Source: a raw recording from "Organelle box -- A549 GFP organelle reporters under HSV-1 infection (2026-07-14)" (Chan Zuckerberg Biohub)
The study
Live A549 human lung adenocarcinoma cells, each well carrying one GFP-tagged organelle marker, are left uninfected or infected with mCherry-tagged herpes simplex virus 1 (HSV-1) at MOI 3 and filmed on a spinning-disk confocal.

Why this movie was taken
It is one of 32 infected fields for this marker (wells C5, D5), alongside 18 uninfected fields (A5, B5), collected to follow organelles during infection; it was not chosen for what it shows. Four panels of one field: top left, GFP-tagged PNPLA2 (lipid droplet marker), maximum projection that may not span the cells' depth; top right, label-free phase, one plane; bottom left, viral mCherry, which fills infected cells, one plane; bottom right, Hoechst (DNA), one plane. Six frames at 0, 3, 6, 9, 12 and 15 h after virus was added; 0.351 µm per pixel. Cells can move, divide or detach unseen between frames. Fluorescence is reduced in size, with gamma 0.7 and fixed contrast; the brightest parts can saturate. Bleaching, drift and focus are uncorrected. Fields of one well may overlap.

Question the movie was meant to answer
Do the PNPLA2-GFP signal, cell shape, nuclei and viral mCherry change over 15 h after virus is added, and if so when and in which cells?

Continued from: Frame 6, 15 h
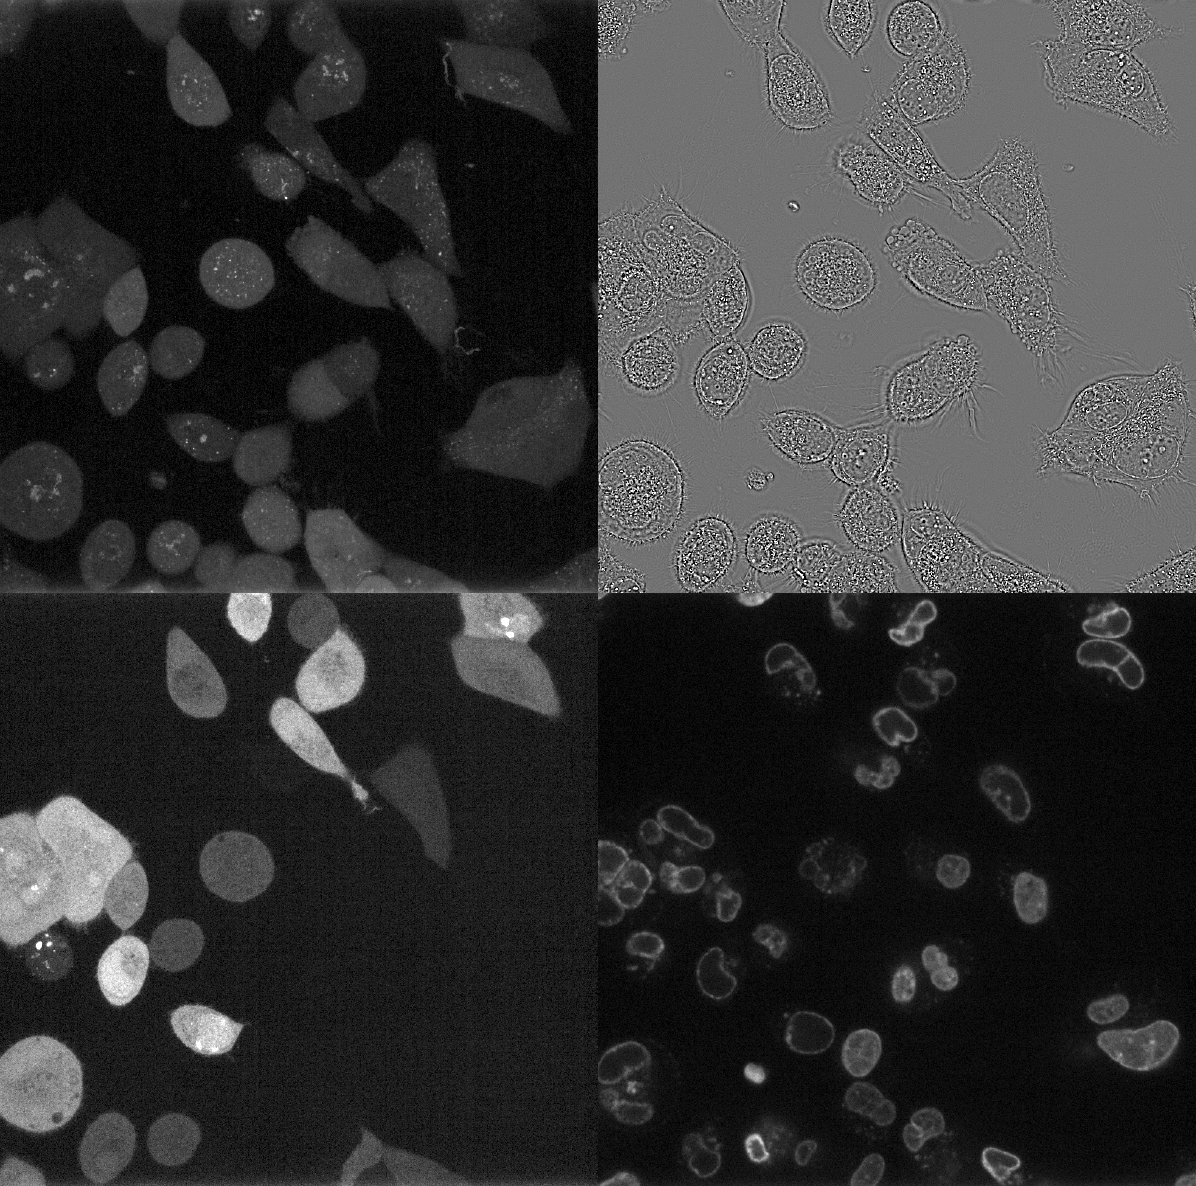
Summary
HSV-1 expresses its genes in the nucleus and remodels its host, while PNPLA2, a lipase, sits partly on lipid droplets and partly in a diffuse pool. At 0 h, A549 cells were mostly spread, with variable PNPLA2 puncta and haze. One cell was in metaphase and had divided by 3 h. Some blebbing and nuclear fragmentation predated viral expression. No mCherry was detectable until 6 h, when one cell was clearly positive and others weak. Expression then strengthened and recruited new cells through 15 h, asynchronously even between neighbours. Rim-weighted, hollow nuclei became common among expressors from 9 h, consistent with replication compartments displacing chromatin, although the compartments themselves are unlabelled. From 6 h cells rounded and the sheet opened, sometimes before mCherry was detectable. In the left-edge group, several cells levelled their PNPLA2 and mCherry, suggesting partial fusion, and PNPLA2 formed a thread-like network at 9 h that became clumps by 12 h; threads or clumps had appeared in other expressors by 15 h. One shrunken remnant is probably a dead cell, but a similar dense nuclear body was nearby at 0 h, so no death can be tied to infection. The right-hand island stayed spread and mCherry-negative.

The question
Largely yes, with limits. Viral mCherry clearly changes: absent at 0 and 3 h, present at 6 h, and rising in most expressors through 15 h. Nuclei hollow mainly in expressors (9–15 h), sometimes before obvious mCherry: about 9 of 21 measurable nuclei by 15 h, against 2 of about 80 in three uninfected fields. Cells round and retract from 6 h: covered area falls from about 75% to 52%, with similar falls in two other infected fields, while the three uninfected fields rise to about 88–99%. Retraction therefore goes with infection of the well, although which mCherry-negative cells are infected is unknown. PNPLA2 becomes threaded or clumped in some expressors from 9 h, while others remain punctate; uninfected cells show fine perinuclear strands and occasional short threads, but no comparable network was seen. Its haze also dims. From 6 to 15 h it falls to about 50–70% in strong expressors and 70–80% in two negative regions, but only to about 90–98% in uninfected fields, so bleaching alone is an unlikely explanation. Viral shutoff of host mRNA, known from other work (PMC7925104), could contribute. Three-hour gaps, single-plane nuclei and changing focus limit exact ordering.

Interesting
1. PNPLA2's network may be transient, appearing at 9 h and condensed by 12–15 h. The lipase may move onto remodelled membranes, or droplets may cluster along them. When its delivery to droplets is blocked in other cells, PNPLA2 accumulates at ER exit sites (PMC3138737), so blocked delivery is another possibility. I am fairly sure of the shape change and unsure of the compartment. Test with a neutral-lipid dye and ER, ERGIC, Golgi and mitochondrial markers, filmed more often.

2. Intense mCherry spots appear in some expressors from 9 h and mostly increase, though those in the compact cell decline in this plane by 15 h. One small round cell gains bright spots by 15 h despite weak diffuse signal, and similar cells occur in other infected fields. Reporter aggregates, viral assembly sites or acid-resistant mCherry in lysosomes could explain this. The spots are clear, their identity unknown. Test with capsid and LAMP1 staining or correlative electron microscopy.

3. Infection appears delayed or stalled in some cells. The triangular cell stays weak from 9 to 15 h, and the island stays negative, although an ideal MOI of 3 would leave only about 5% of cells without virus. In fibroblasts, a nominal MOI of 2 gave viral protein in only about half the cells, and many others were judged abortively infected (PMC6570482). Low effective dose, innate restriction or later secondary infection are possible; confidence is moderate. Test with ICP4 staining, genome labelling and a replication inhibitor.

